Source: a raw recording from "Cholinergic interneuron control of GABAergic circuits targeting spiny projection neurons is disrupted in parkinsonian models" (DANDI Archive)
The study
The authors ask how striatal cholinergic interneurons, which release acetylcholine, act on GABAergic circuits targeting spiny projection neurons, comparing healthy mice with mouse models of Parkinson's disease.

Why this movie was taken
It is one of many repeated trials, in control and Parkinson's-model mice, made to measure electrically evoked acetylcholine release. This one is from a Parkinson's-model male C57BL/6 mouse (keyword: dopamine depletion; mouse 1, slice 4, field 4, trial 3): striatum in a live 280 µm sagittal slice, two-photon imaging at 920 nm. GRAB-ACh3.0 is a membrane sensor that brightens on binding extracellular acetylcholine. Left: fluorescence, fixed contrast. Right: dF/F against the 3 s before the pulse, black -20% to white +150%. The scanned disc is 50 µm across; black corners and central dot are unscanned. The clip runs 0 to 9.658 s, 189 frames, about 0.05 s apart. One electrical pulse is logged at 4.95 s, from a bipolar electrode outside the field. No drug is named for this trial. Frames are smoothed over three time points and in space (more on the right), so fast or fine changes are blurred; flicker is photon noise. Motion and bleaching are uncorrected. Structures are unlabelled; the trial was not chosen for its content.

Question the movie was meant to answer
Does the acetylcholine signal change around the single pulse, and if so when, where, how strongly and for how long?

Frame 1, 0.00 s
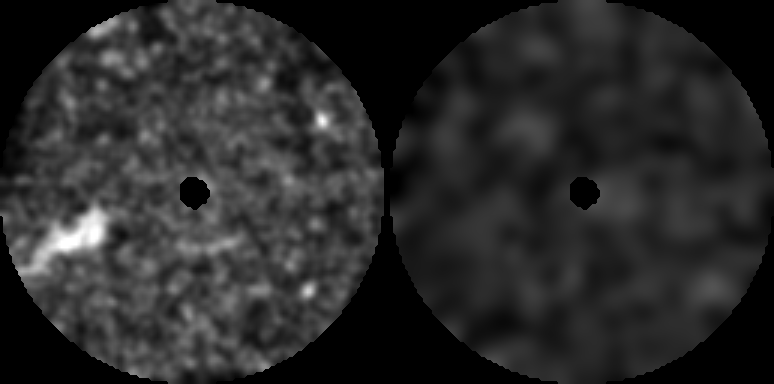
Striatal neuropil is at rest here, about five seconds before the pulse. Its acetylcholine comes mainly from cholinergic interneurons, a percent or two of striatal neurons, whose dense, branching axons reach most of the tissue. In other slice work these cells fire spontaneously, and acetylcholinesterase clears the released transmitter quickly. Acetylcholine acts through muscarinic receptors and through nicotinic receptors, including those on GABAergic interneurons that inhibit spiny projection neurons. Dopamine normally restrains the cholinergic interneurons, largely through D2 receptors (PMC11865219); in this dopamine-depleted mouse that brake should be weakened, though models disagree on whether release ends up higher, lower or unchanged (PMC11578179), and one trial cannot show it.

GRAB-ACh3.0 sits in cell membranes, so the fine, grainy fluorescence across the disc probably comes from many tightly packed processes, too thin to resolve. The brighter elongated structure at one edge and the small bright spots may be sensor-rich processes or autofluorescent material; their brightness alone does not mean more acetylcholine.

The dF/F averages about 5% across the field, an even offset rather than an event, with only faint patches of the kind photon noise gives. Ongoing tonic acetylcholine would be hidden within the baseline. The pulse will test how much acetylcholine local axons release together, and how fast it clears.

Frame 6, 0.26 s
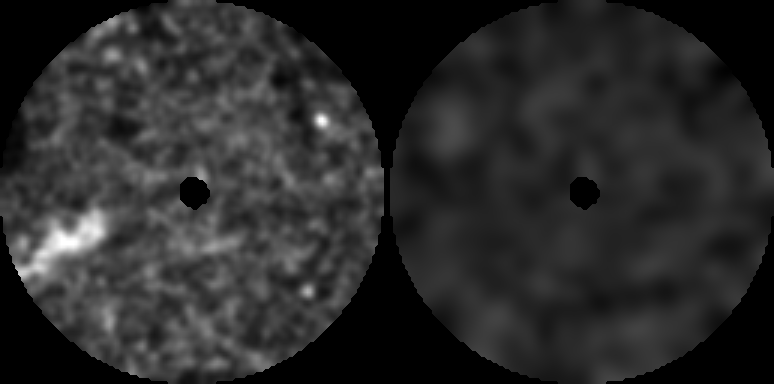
The striatal neuropil stays at rest over this quarter second, with no acetylcholine release large enough to rise above the noise. GRAB-ACh3.0 dF/F keeps the same even offset of about 5-6% across the disc; faint patches appear and fade in different places within a few frames, as photon noise does, and none grows, spreads or holds its position.

This does not mean that the cholinergic interneurons are silent. In slices they typically fire a few spikes per second without input, so one or more spikes could fall within such an interval. If so, the release was probably too small, too local or too poorly synchronized across their axons to show here, or it forms part of the steady tone already counted in the baseline. The bright elongated structure and the spots keep their places and show no matching dF/F rise, so their brightness is a standing property rather than a sign of release.

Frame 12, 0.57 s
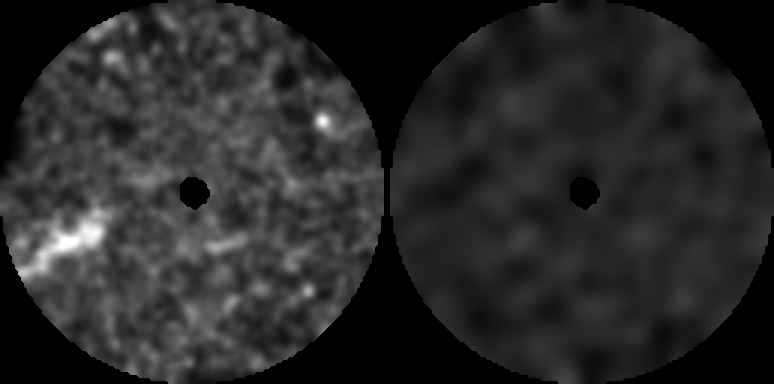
The striatal neuropil is still at rest, and no acetylcholine release stands out from the noise. The faintly raised GRAB-ACh3.0 patch near the disc's edge at 0.26 s is weaker by 0.36 s and then breaks up into the general flicker. Smoothing over three time points would make a noise fluctuation last about that long, so the patch is not good evidence of a local release.

The dF/F baseline comes from the 3 s before the pulse, which has not begun yet. The field now averages about 4%, down from about 6% at 0.26 s, so sensor fluorescence is slightly above its level in that later window. A smooth, field-wide slide of this size is most simply bleaching, and it could hide a small change in resting acetylcholine tone, so tone in the two periods can only be called similar to within a few percent.

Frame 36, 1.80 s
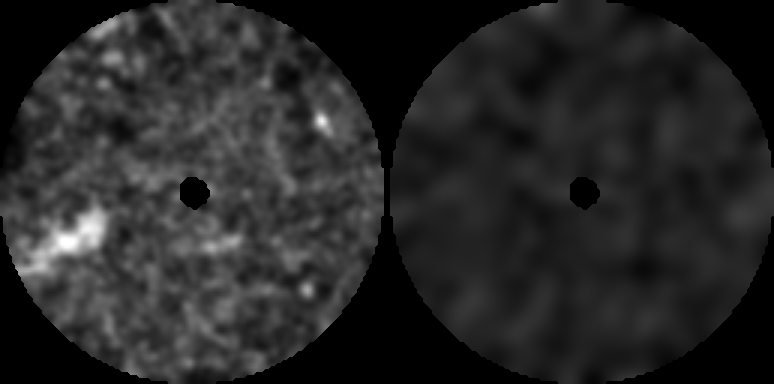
The striatal neuropil stays at rest for another 1.2 s, with no spontaneous acetylcholine release that stands out. GRAB-ACh3.0 dF/F remains near zero across the disc, and its faint light and dark patches fall in different places from one moment to the next instead of building or spreading.

This longer wait says more than the earlier notes could. Cholinergic interneurons firing at their usual slice rates would probably each spike at least once in this time, and in other slice work GRAB-ACh3.0 takes hundreds of milliseconds or more to dim after release. A large, field-wide burst should therefore have left a visible tail. Its absence suggests that any ongoing firing is not synchronized enough across the local axons to lift acetylcholine visibly above tone. Dopamine depletion may have changed that tone, but dF/F cannot show its absolute level.

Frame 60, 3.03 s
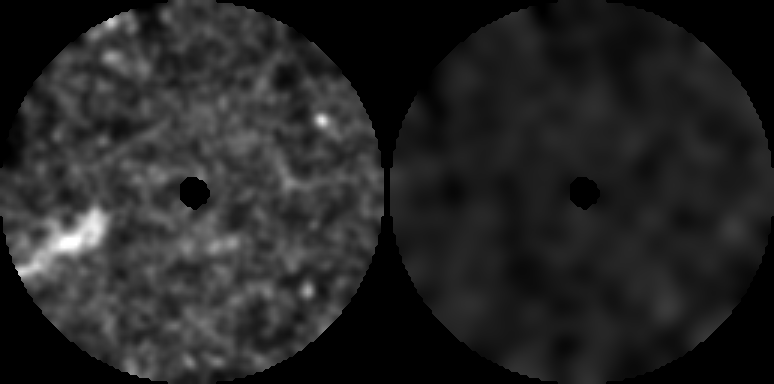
The striatal neuropil remains at rest, with no acetylcholine release visible above the noise: GRAB-ACh3.0 dF/F stays near zero across the disc, and its faint patches do not persist or spread. From about 1.95 s the tissue is in the window that defines its own baseline, so an average near zero is now expected. A brief, field-wide release would still stand out, and none does. Spontaneous spikes in cholinergic interneurons therefore probably still add only small or scattered amounts to the tone, if they occur.

The tissue also holds still. The bright elongated structure, the small spots and a thin, bent line, probably a fine neurite, keep their places, so the same membranes are being sampled throughout. That makes drift an unlikely source of false signal so far, and it gives the coming pulse a quiet reference.

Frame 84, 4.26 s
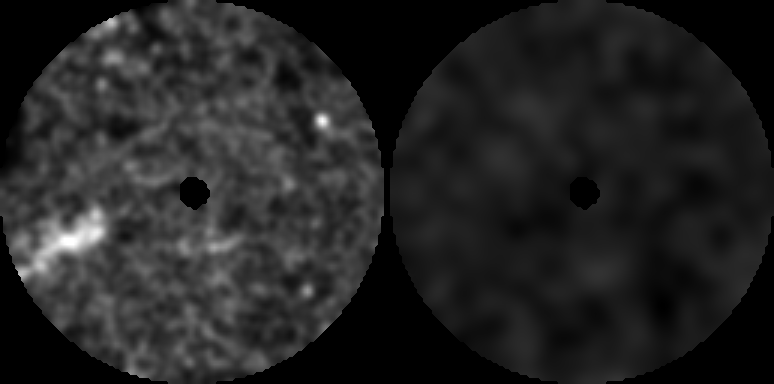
The striatal neuropil stays at rest, with no visible acetylcholine release, about 0.7 s before the pulse. GRAB-ACh3.0 dF/F remains near zero across the disc. The strongest departure, a small dip beside the unscanned centre at 3.44 s, is absent in the views about 0.2 s before and after it, so it is probably noise rather than a local fall in acetylcholine.

The quiet stretch matters for the test to come. Striatal cholinergic axons carry muscarinic M2/M4 autoreceptors, which in other work suppress further release after acetylcholine rises (PMC11865219), although M4 autoreceptor function is reported to be reduced after dopamine loss (PMC11578179). With no large release visible for more than four seconds, the terminals have probably not just been inhibited or depleted by a synchronized burst, beyond whatever tonic acetylcholine imposes. A response to the pulse should therefore start from a steady state rather than on the tail of an earlier event.

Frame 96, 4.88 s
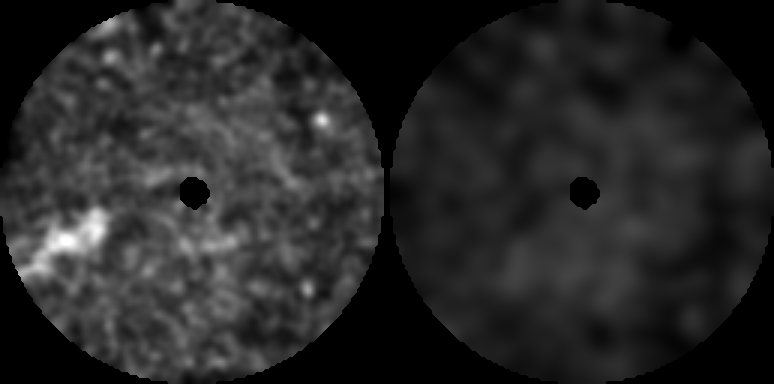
The striatal neuropil stays at rest until about 4.78 s, with GRAB-ACh3.0 dF/F near zero. At 4.88 s the sensor brightens faintly, by roughly 10 to 15%, over much of the central disc and the neuropil on one side of it, while parts of the rim stay near baseline. This rise is broader and more coherent than the earlier flicker, so it may be the first sign of acetylcholine release.

It should not be read as release before the pulse at 4.95 s. Smoothing over three time points mixes in the next scan, at about 4.93 s, which probably spans the pulse. A spontaneous release or a noise fluctuation remains possible; if the pulse is the cause, the rise should grow within the next frames. The uneven pattern may partly reflect which points were scanned after the pulse, so it does not yet show where axons release most. The bright structure and spots hold still, arguing against tissue movement.

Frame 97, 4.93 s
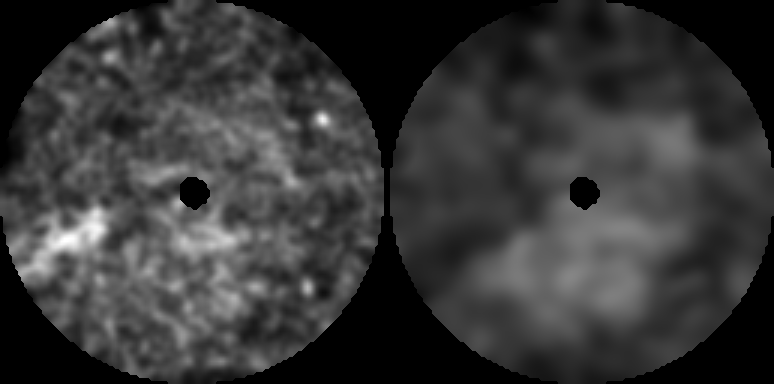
The striatal neuropil is now releasing acetylcholine. GRAB-ACh3.0 dF/F climbs from roughly 15% to about 50-60% in its strongest patches within one frame, in much the same area that was faintly raised at 4.88 s. This growth supports the earlier reading of a pulse response and makes a noise fluctuation unlikely. Smoothing mixes in the scan after the pulse, so the exact onset cannot be read.

The pulse probably depolarizes cholinergic axons directly, opening calcium channels and making many release sites discharge nearly together, which spontaneous firing did not visibly do. Recruitment of excitatory inputs could add to this.

The rise is uneven in two ways. It falls off from the centre, averaging about 35% there and 10% near the rim; other trials of this study, including one in a control mouse, show the same centre-first order, so this is probably scan order rather than release spreading outward. Within the central area one side rises about twice as far as the other, which scan order does not obviously explain and denser release sites could. The bright elongated structure rises by only about 5% so far, but it lies outside the early central area, so it cannot yet be judged.

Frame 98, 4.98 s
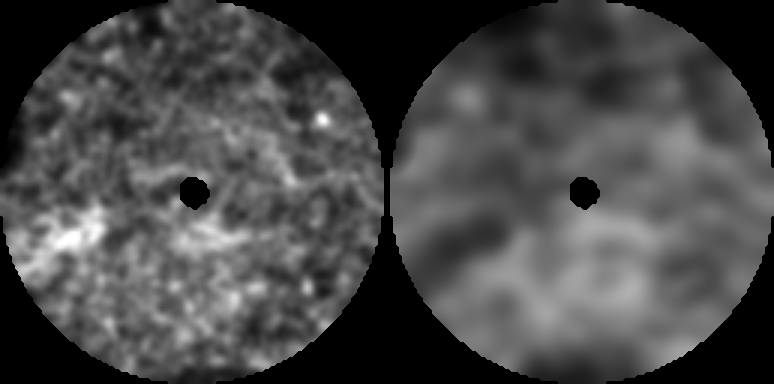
Acetylcholine release is now evident across most of the striatal neuropil, not just in the area that rose first. GRAB-ACh3.0 dF/F reaches roughly 80-95% in the strongest patches, and much of the formerly weak rim climbs to about 40-50%. The early unevenness was therefore probably partly a matter of scan timing and smoothing, as the previous note allowed. This nearly simultaneous rise fits many release sites along the dense cholinergic axons firing together better than acetylcholine spreading from one source, since acetylcholinesterase normally limits its reach.

The response is still uneven: the side that led remains strongest, while patches near the opposite rim lag. Release-site density or sensor level could explain this, as could noise in the smallest patches. The bright elongated structure still shows little dF/F rise, perhaps because autofluorescence or unresponsive sensor dilutes its signal, so low local acetylcholine cannot be assumed. Because sensor binding takes time, the continuing rise need not mean continuing release.

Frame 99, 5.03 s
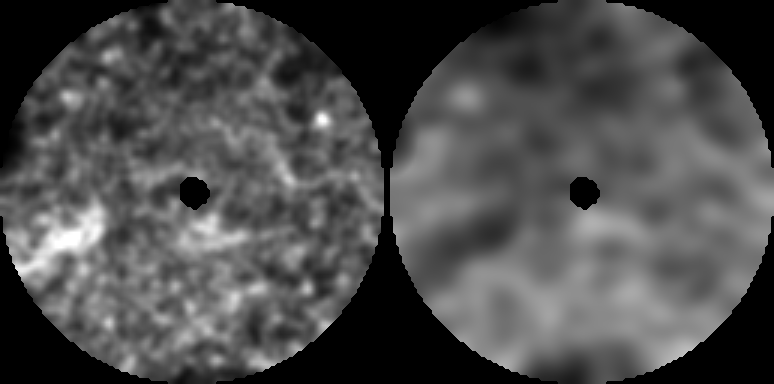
The acetylcholine signal is at its crest: the steep GRAB-ACh3.0 rise has stopped within about 0.1 s of the pulse, with the field averaging 47% dF/F against 43% at 4.98 s and the strongest patches near 80-100%. The level is not held evenly. Neuropil next to the unscanned centre has already slipped by about 4 points on average, and by about 8 on the strongly responding side, while the rim still gains about 10. The centre also rose first, so this most likely reflects when each point is scanned rather than acetylcholine moving outward. Release was therefore probably a brief, synchronized discharge. Acetylcholinesterase may already be removing transmitter while the slower sensor stays bound, and smoothing lowers the apparent peak.

All three scans blended here should fall after the pulse. The side that led is still strongest and the opposite rim weakest, which points to differences in release-site density, sensor content or background fluorescence. The bright elongated structure reaches only about 20-25% dF/F beside neuropil at about 55%, yet it brightens by a broadly similar amount in absolute terms. That is what ordinary responding neuropil over a bright, non-responding background would give.

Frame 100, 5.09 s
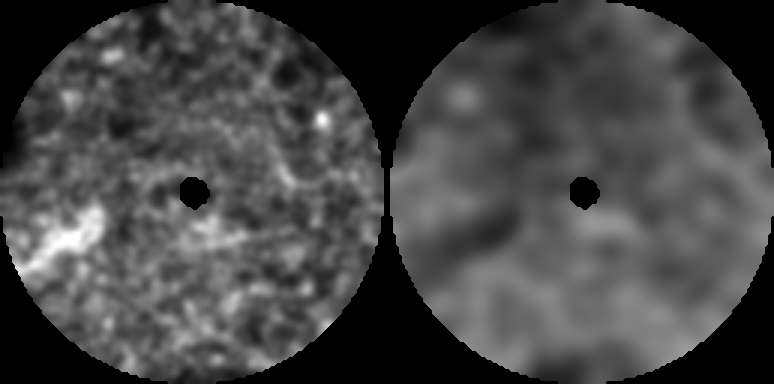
The striatal neuropil is probably past its acetylcholine peak and starting to clear the transmitter, about 0.14 s after the pulse. GRAB-ACh3.0 dF/F slips by roughly 10 percentage points over much of the disc: the bright band beside the unscanned centre falls from about 85-90% to 75-80%, and the weaker neuropil on the opposite side dims too. The drop is small, but its breadth suggests more than flicker; a continued decline would confirm it.

Acetylcholinesterase hydrolyzing transmitter throughout the neuropil, after release has largely ended, would produce such a shared fall. Free acetylcholine has probably dropped faster than the signal, because the sensor must also unbind it. Bleaching is an unlikely cause, since the long baseline showed no such loss in so short a time.

The strong and weak regions keep their places as they dim, so there is no sign of acetylcholine spreading from the stronger side into the weaker one.

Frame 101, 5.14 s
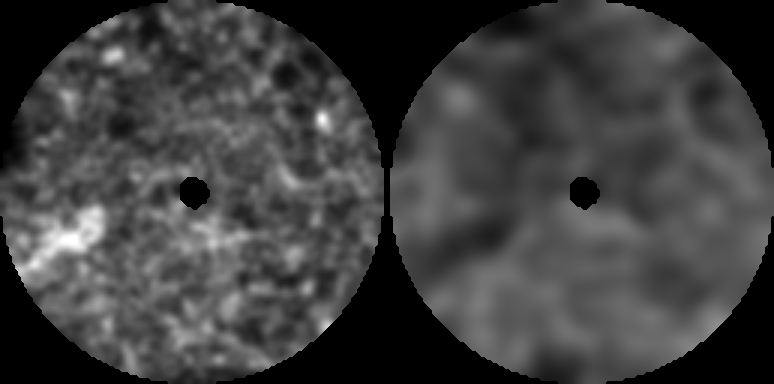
The striatal neuropil is now clearly clearing its acetylcholine, about 0.19 s after the pulse. GRAB-ACh3.0 dF/F drops by another 8 percentage points on average, to about 31%, and the bright band beside the unscanned centre falls from about 70% to 55%. This second shared fall confirms the decline suspected at 5.09 s and makes flicker an unlikely cause.

Any release still under way is too small to offset clearance, so the pulse probably triggered one brief discharge. Acetylcholinesterase is the likely main remover: in other striatal slices, a drug that inhibits it lengthens evoked GRAB-ACh3.0 signals (PMC13449880). M2/M4 autoreceptors could help keep further release low; this trial cannot separate them. The sensor's own unbinding also shapes the fall, so the free transmitter may already be well below what the signal suggests.

Strong areas lose about 14 points and weak ones about 3, as roughly proportional decay would predict, and the pattern stays recognizable. That fits local clearance throughout the neuropil rather than acetylcholine redistributing between regions.

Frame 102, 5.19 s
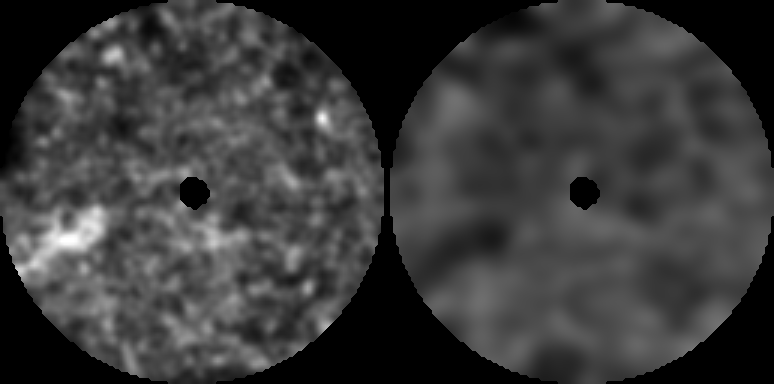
The striatal neuropil keeps clearing its acetylcholine, about 0.24 s after the pulse. GRAB-ACh3.0 dF/F falls by about 6 percentage points on average, to 25%, and the band beside the unscanned centre drops from about 55% to 40%. Field and band are thus close to half their crest, only about 0.15 s after the signal stopped climbing. No second rise appears, so a large, delayed wave of release, for example from interneurons re-excited by the local network, is unlikely so far.

Because the sensor unbinds with a lag, the free transmitter pulse was probably shorter still, as expected where acetylcholinesterase is dense. Such a brief pulse could suit fast nicotinic receptors on GABAergic interneurons, while slower muscarinic signalling would outlast it; neither is measured here.

A small dark patch beside the centre deepens beyond its surroundings, but in one frame this may be noise. The bright elongated structure has fallen from about 20-25% at 5.03 s to about 8%, so its weak response rose and fell with the neuropil and was not merely delayed.

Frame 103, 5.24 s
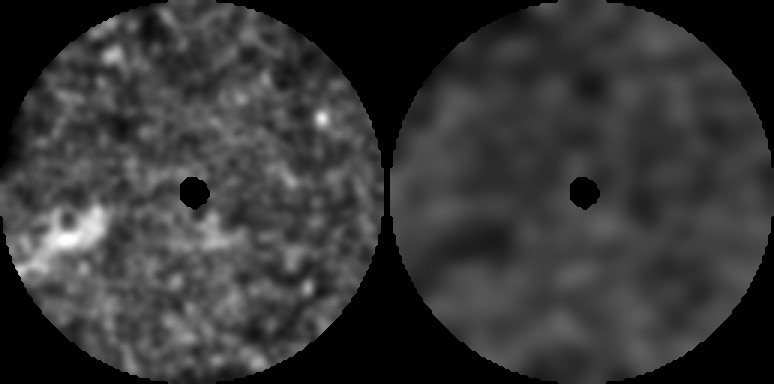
The striatal neuropil is still clearing acetylcholine about 0.29 s after the pulse, but in smaller steps. GRAB-ACh3.0 dF/F falls by about 5 percentage points on average, compared with 8 at 5.14 s, leaving most of the neuropil at about 14-26% and the brightest remnants near 40%. A slowing fall is expected when transmitter removal and sensor unbinding are both roughly proportional to what remains, so it does not require renewed release.

The strong band beside the unscanned centre is breaking into patches, probably because regional differences are shrinking toward the noise. The small bright spots left in it are therefore not evidence of new release.

The dark patch beside the centre persists in place, at about 5% while the field averages 20%. It is not a non-responding spot, since it reached about 50% at 4.98 s; it has lost its signal faster than its neighbours. Locally quicker clearance could do that, but so could noise, which these smoothed frames share. The bright elongated structure holds near 7%, well below its surroundings.

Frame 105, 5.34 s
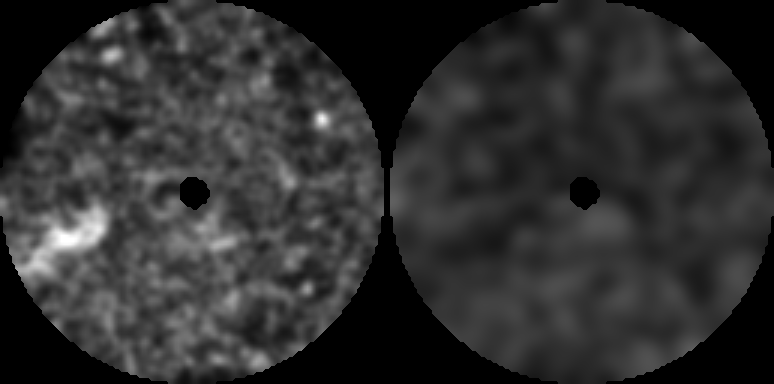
The striatal neuropil has cleared most of the evoked acetylcholine signal about 0.39 s after the pulse. GRAB-ACh3.0 dF/F falls from an average of 20% to about 11%, through a shared dimming at 5.29 and again at 5.34 s, so most of the disc is now at about 6-17%. The slowing fall still fits acetylcholinesterase removing transmitter while the sensor unbinds it. Free acetylcholine may already be near resting tone, with the residual signal largely reporting sensor still bound.

A patch beside the unscanned centre, within the formerly strong band, stays near 35% as its surroundings dim. It overlies brighter sensor fluorescence and holds its place, so it may be a strongly responding spot, but blended scans and noise make prolonged local release a weak inference. The dark patch on the other side of that band has meanwhile reached zero, so it has lost its whole response while the field keeps about a quarter of its own. Its persistence makes a local difference in clearance or sensor more plausible, though one trial cannot separate that from noise.

The bright elongated structure stays near 6% and contrasts less with the neuropil because the neuropil has fallen toward it.

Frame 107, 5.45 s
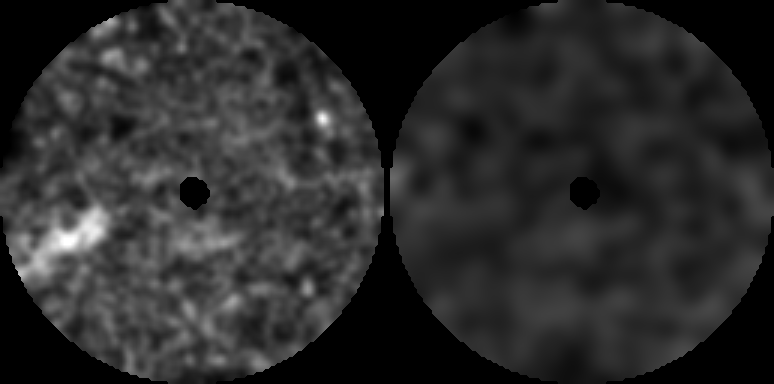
The striatal neuropil has nearly finished clearing the evoked acetylcholine signal, about 0.5 s after the pulse. GRAB-ACh3.0 dF/F slips from an average of about 11% to 7%, with most of the disc at about 2-11%. The movie thus shows a steep early fall followed by a shallow tail. That tail probably reflects the last sensor molecules unbinding, although a little acetylcholine remaining above tone could look the same.

The patch beside the unscanned centre that stood near 35% dims to about 10-15% and loses its outline. This weakens the case for prolonged local release there and fits noise on top of a strongly responding area that decays with its neighbours. The strongly responding neuropil as a whole still averages about 12%, against 3% in the weakest, so the tail keeps the pattern of the response. Most remaining light and dark patches are within the range of flicker.

No rebound or dip of the whole field below baseline appears, so this trial gives no sign so far of a second release wave or a pause in tonic release large enough to detect.

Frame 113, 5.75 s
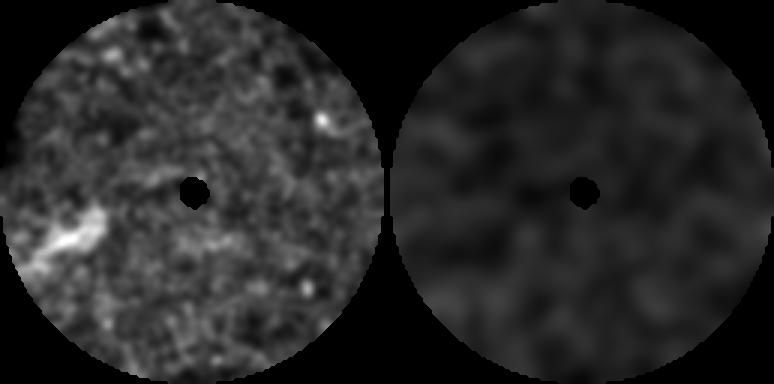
The striatal neuropil has lost nearly all of its evoked acetylcholine signal by 0.8 s after the pulse, but the last part goes unevenly. GRAB-ACh3.0 dF/F stops falling for about 0.1 s, averaging about 6% from 5.50 to 5.60 s, then drifts to about 3% at 5.75 s. During the stall the strongly responding side near the centre rises by about 4 points and then falls again. That bump is about as large as the biggest flicker seen there before the pulse, so noise is enough to explain it; a small late release, for example from re-excited interneurons, is possible but not shown.

The neuropil that responded most strongly is still about 6 points above the weakest at 5.75 s. A slow remainder, from bound sensor or a little free transmitter, therefore probably persists although it is hard to see in any one frame.

A darker strip between the centre and the rim lasts from about 5.60 to 5.75 s, changing shape. It could be noise or slight tissue movement; it is too local to show a pause in cholinergic firing, which should lower the signal more broadly.

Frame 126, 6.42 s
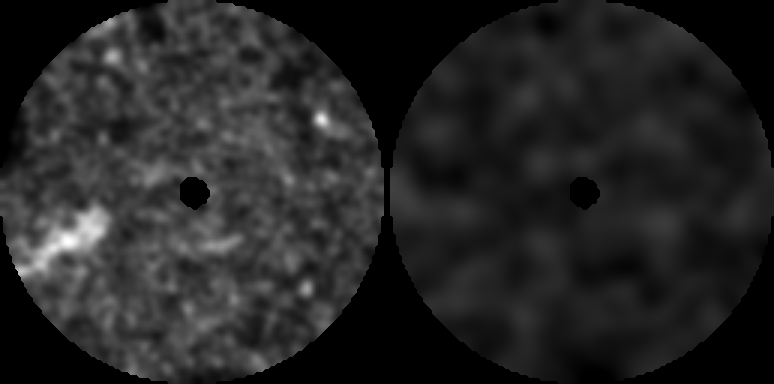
The striatal neuropil is close to its resting acetylcholine signal and stays there to almost 1.5 s after the pulse. GRAB-ACh3.0 dF/F drifts from about 3% to zero across the disc, with faint patches that change place and shape as they did before the pulse. Averaged over the field, the signal still sits about 3% above the bleaching trend near 6.1 s and 1-2% above it at 6.4 s, and the neuropil that responded most stays about 3-4 points above the weakest. A small, slow residue therefore outlasts the visible transient, perhaps the last bound sensor or a little lingering acetylcholine.

The darker strip seen from about 5.60 to 5.75 s is still partly there at 5.86 s but breaks up by 5.96 s, which favours noise or slight movement over a lasting change.

No second release wave appears, and the whole field does not dip below baseline. In other work, cholinergic interneurons can pause after a synchronized burst, an effect that dopamine promotes through D2 receptors (PMC12187130) and that depletion might weaken, and autoreceptors can hold release down for a while. Either could be happening here unseen if resting tone occupies little of the sensor, so the flat signal does not show that normal firing has resumed.

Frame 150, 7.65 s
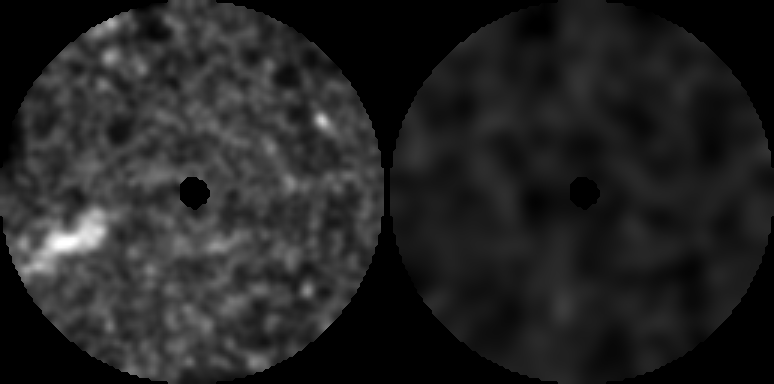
The striatal neuropil settles at its resting acetylcholine signal from about 1.5 to 2.7 s after the pulse, with no visible second release. GRAB-ACh3.0 dF/F slides evenly from about zero to -2%, as gradual bleaching would produce. The slight excess in the most strongly responding neuropil, still about 3-5 points at 6.6-7.1 s, is lost by about 7.5 s. A small raised patch beside the unscanned centre at 7.45 s is absent about 0.2 s before and after, so it is probably noise.

In other work, a pause in cholinergic interneurons can be followed by rebound firing, often within a second or two. No synchronized, field-wide rebound appears here, although scattered spikes would be hidden, as they would have been before the pulse. One pulse therefore left no lasting shift in acetylcholine that this trial can resolve; a change of a few percent could be lost in noise or offset by bleaching.

The bright elongated structure and the spots keep their places and nearly their brightness, so the return to baseline is unlikely to reflect tissue drifting out of focus.

